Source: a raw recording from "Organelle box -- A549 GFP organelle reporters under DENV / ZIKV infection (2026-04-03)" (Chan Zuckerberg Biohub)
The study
Live A549 human lung adenocarcinoma cells, each well carrying one of six GFP-tagged organelle markers, were imaged in 3D every 6 h under four conditions: two uninfected replicate wells, dengue virus and Zika virus. The collection lets a marker be compared across conditions; with RPL36 there are 8 dengue fields (well C4), 9 Zika fields (D4) and 17 uninfected fields (A4, B4).

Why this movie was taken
It is one dengue field from well C4, not selected for what it shows. Left panel: GFP-tagged RPL36, a marker for ribosomes, as a maximum projection that may not span the cells' whole depth, reduced in size, gamma 0.7, with possible saturation. Right panel: label-free phase of the same field, one plane. Scale 0.352 µm per pixel; spinning-disk confocal. Only 4 frames, at 0, 6, 12 and 18 h after the first; filming began a few hours after virus was added, dose not given. No channel reports which cells are infected. Contrast is fixed; bleaching, drift and focus are uncorrected. Cells can move, divide or detach unseen between frames, and fields of one well may overlap.

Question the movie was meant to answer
Does the level or distribution of the RPL36 signal, or the shape and number of the cells, change over 18 h in a dengue-exposed well, and does any change differ from uninfected or Zika wells?

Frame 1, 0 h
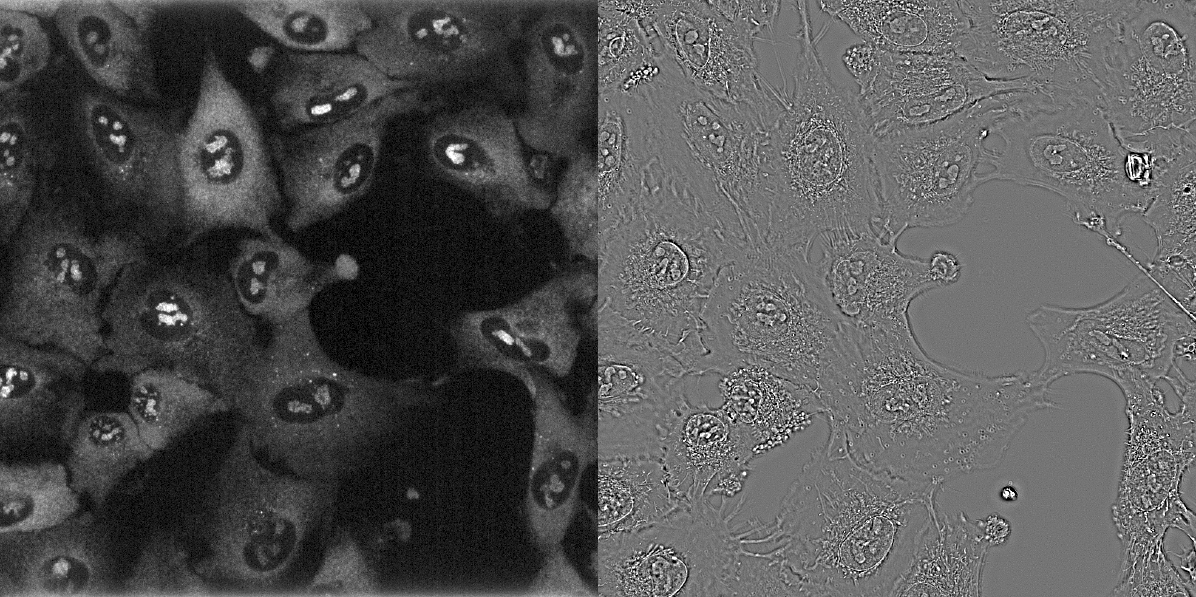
These A549 lung epithelial cells are making ribosomes and using them, and tagged RPL36 marks both ends of that pathway. RPL36 is a large-subunit protein: it is made in the cytoplasm, imported into the nucleus, assembled with rRNA into pre-60S particles in nucleoli, then exported to translate. That explains the pattern here, with intense, lobed nucleoli in dark nucleoplasm and a diffuse cytoplasmic pool of mature subunits, perhaps with some unassembled protein.

Dengue depends on this machinery. Its positive-strand RNA is translated by host ribosomes at the ER. Other work shows that infection represses host translation, in A549 cells too [PMC5225315], and that some capsid protein enters nucleoli [PMC7168633]. The experiment asks whether ribosome supply or location shifts as infection proceeds.

Most cells look healthy and in interphase: flat, spread and in contact around open, cell-free gaps. Two touching neighbours differ. Their nuclei are small and round, and RPL36 is split among many specks and short strands instead of a few large nucleoli, while phase shows a granular cell body with small blebs. They are probably young daughters whose nucleoli are still fusing, so the population is already dividing; nucleolar stress is less likely. RPL36 level varies between neighbours, probably from uneven tag expression. A few cells carry cytoplasmic puncta of unknown identity, and one beside the gap has a rounded bleb or attached fragment. None of this identifies infected cells.

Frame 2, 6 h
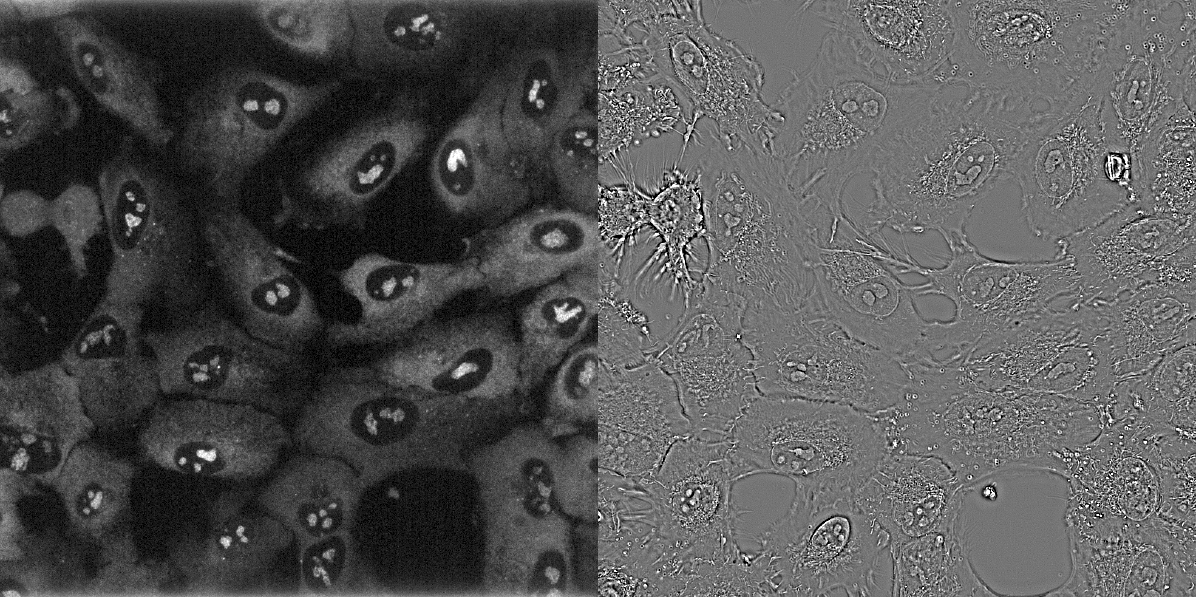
The A549 sheet has rearranged while ribosome production appears to continue. Cells have spread or crawled into much of the large gap, and bare substrate falls from about 16% to 7% of the field, although a new opening surrounds a rounded pair at one side. Such movement needs actin-driven protrusion and changing contacts; division may contribute, but 6 h gaps make most cells hard to trace. One likely exception, beside the gap, keeps its intense V-shaped nucleolus although its nucleus has turned.

Across intact cells, RPL36 still fills nucleoli and cytoplasm around dark nucleoplasm, at nearly unchanged nucleolar intensity. This argues against widespread nucleolar breakdown, though steady pools cannot show whether synthesis or translation rates have changed.

The rounded pair is most likely one cell completing division. Two bodies of similar width are joined by an RPL36-filled neck about half as wide, as a cleavage furrow would leave them, and their RPL36 is even throughout, without nucleoli, as expected after nucleoli disassemble in mitosis. The spiky retraction fibres in phase are what a rounding cell leaves attached to the substrate. Joined, nucleolus-free pairs like this also occur in uninfected wells, so the figure is not evidence of dengue injury, though a contracting, dying pair is not fully excluded. The earlier rounded body at the gap edge is no longer visible; its fate was missed.

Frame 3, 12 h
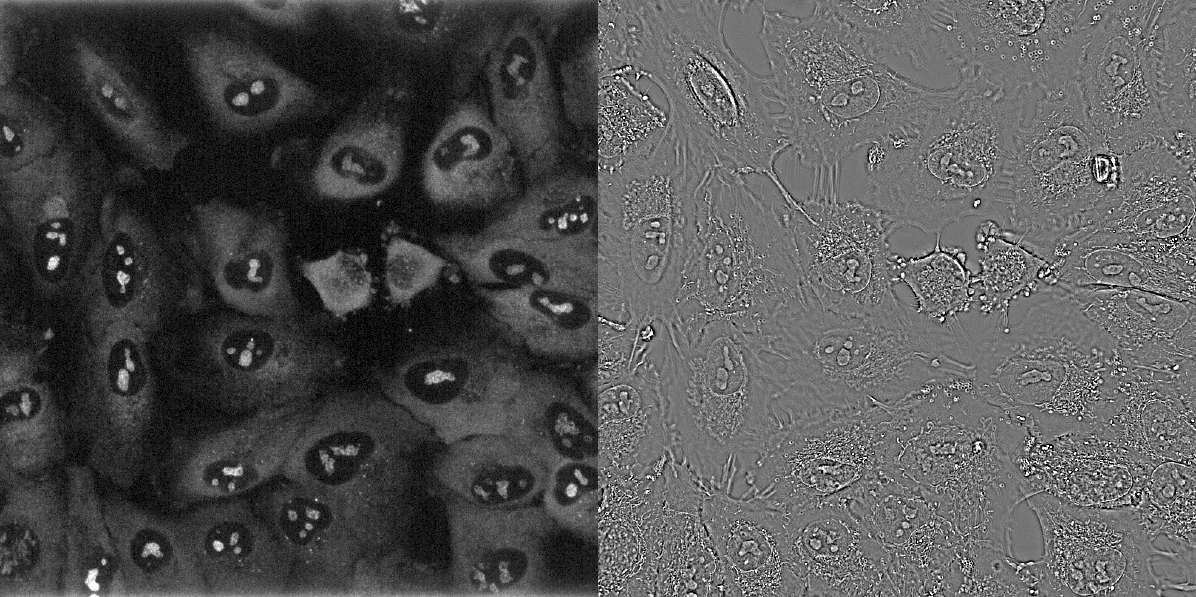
Two neighbouring cells have probably just divided and are rebuilding their nucleoli. They are small, angular and close together, and each contains a dim nuclear area with fine RPL36 specks instead of large nucleoli. That fits early G1: the nuclear envelope has re-formed around chromatin, ribosomal protein is being re-imported, and nucleolar material is gathering around restarting rDNA. Cells with the same speckled nuclei occur in an uninfected well, so this state needs no infection. The blebs at their edges fit the cortical activity of late division and respreading, though a dying pair could also bleb. Their strong cytoplasmic RPL36 probably reflects thickness more than extra ribosomes. The gap-edge cell seen there earlier may be the parent, but division itself was missed.

Where the rounded pair lay at 6 h there is now a flat cell with several intense nucleoli and no collapsed mass, which fits completed division and respreading without proving lineage. Neighbours have spread over most of the lower gap, and bare substrate has fallen to about 2% of the field. Elsewhere nucleoli remain intense and lobed, with average nucleolar RPL36 within about 10% of its starting level, so 12 h of filming shows no field-wide ribosomal collapse or cell loss attributable to dengue.

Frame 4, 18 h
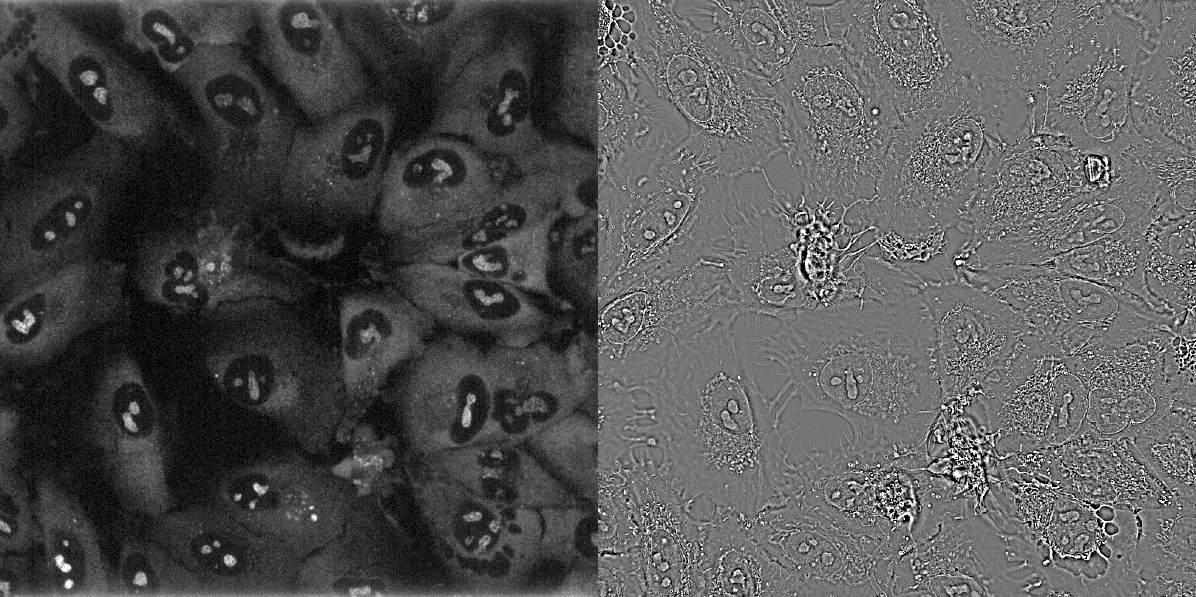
Some cells now appear to be dying or under severe stress, while most of the sheet continues to maintain its ribosome supply. Two contracted, nucleus-free masses have appeared, one in the centre and one lower in the sheet, with spiky retraction fibres in phase and patchy, punctate RPL36. Unlike the dividing pair, their contents are clumped, suggesting dead cells or remnants, partly over living neighbours. A granular body and RPL36 puncta beside another intact nucleus could be engulfed debris, but autophagy is also possible.

A cell at the lower right holds clustered vacuoles that exclude RPL36, yet its nucleoli persist; no cell in that area had them 6 h before. A cell at one corner has a similar cluster. Swollen ER or endosomes could produce them.

The 12 h pair has gone. Near its site lies a crescent-shaped, anucleate fragment holding RPL36, and a flat cell with a re-formed nucleolus may be one daughter; death of either remains possible.

Most other nucleoli stay compact, so damage is local. Clumped, high-contrast material covers about 600-700 µm² here and in a second dengue field, and about 1,200 µm² in a Zika field, but at most about 20 µm² in three uninfected fields at this time, one of them more crowded. That favours virus-associated injury over ordinary turnover, but few fields from single infected wells were compared, and Zika shares it, so it is not dengue-specific.

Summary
A549 cells make RPL36 in the cytoplasm, import it into the nucleus, and assemble it into large ribosomal subunits in nucleoli. Finished subunits are exported for translation, which dengue also needs for its own RNA. Throughout the movie, most cells keep both pools: intense nucleoli in dark nucleoplasm and diffuse cytoplasmic RPL36.

At 0 h the sheet surrounds a large gap, and one pair of neighbours with speckled nucleoli has probably divided recently. By 6 h cells have spread or crawled into much of the gap, and two rounded bodies without nucleoli, joined by a neck, are most likely one cell dividing. At 12 h another, blebbing pair has fine nuclear specks, which suggests nucleoli re-forming after division, although dying cells are not excluded. By 18 h that pair has gone. Two contracted, clumped masses and a crescent-shaped fragment have appeared, and some cells hold vacuoles while retaining nucleoli. The pair may have respread or contributed to this debris. Overall, growth and movement continue until a few cells show stress or death at the end.

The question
This movie answers partly. RPL36 shows no relocation: nucleolar signal stays within about 10% of its start. Mean signal over cell-covered area falls about 13%, against 9% in a second dengue field, 15% in a Zika field and changes of -8% to +5% in three uninfected fields; bleaching, cell density, thickness and focus prevent reading that as ribosome loss. Steady pools also do not measure translation. Visible nuclei rise from roughly 24 to 30, by division, migration or both, so there is no net cell loss in view.

Shape is where wells differ. Rounded or joined cells without nucleoli occur in uninfected fields too, as ordinary division. Clumped, dead-looking material at 18 h covers about 600-700 µm² in both dengue fields and about 1,200 µm² in the Zika field, but at most about 20 µm² in the uninfected fields. Crowding alone is a poor explanation, because one uninfected field ended more crowded with none. This suggests late injury in virus-exposed wells, shared by Zika. It rests on six fields and one well per virus, and no channel shows which cells are infected.

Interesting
1. Vacuoles excluding RPL36 cluster in a lower-right cell at 18 h, with another cluster at one corner. By eye the Zika field also has RPL36-excluding compartments at 18 h, and the three uninfected fields show no comparable clusters. They could be swollen ER, endosomes or macropinosomes; Zika is known to produce ER-derived vacuoles before a paraptosis-like death [PMC6971992], so a virus-linked ER origin is plausible but untested here. ER and LAMP1 markers with dengue NS3 or dsRNA staining, compared across wells, would test this.

2. RPL36 puncta and a granular body lie beside an intact nucleus at 18 h, near a dead-looking mass. A living cell may have engulfed debris, or may be degrading its own ribosomes. Confidence is low because overlap is possible. Optical sections, a pH-sensitive tandem tag on RPL36, and mixing tagged with untagged cells would separate these.

3. One right-hand cell at 18 h has a deeply lobed nucleus with diffuse nucleolar material, beside a smooth, compact neighbour. It could reflect a mitotic error, pressure from swollen perinuclear ER, or overlapping nuclei. Lobed or curved nuclei also occur in an uninfected field and in the Zika field at its first frame, so this may be ordinary A549 variation. Lamin and DNA staining, an infection marker and imaging every 10 minutes would help.

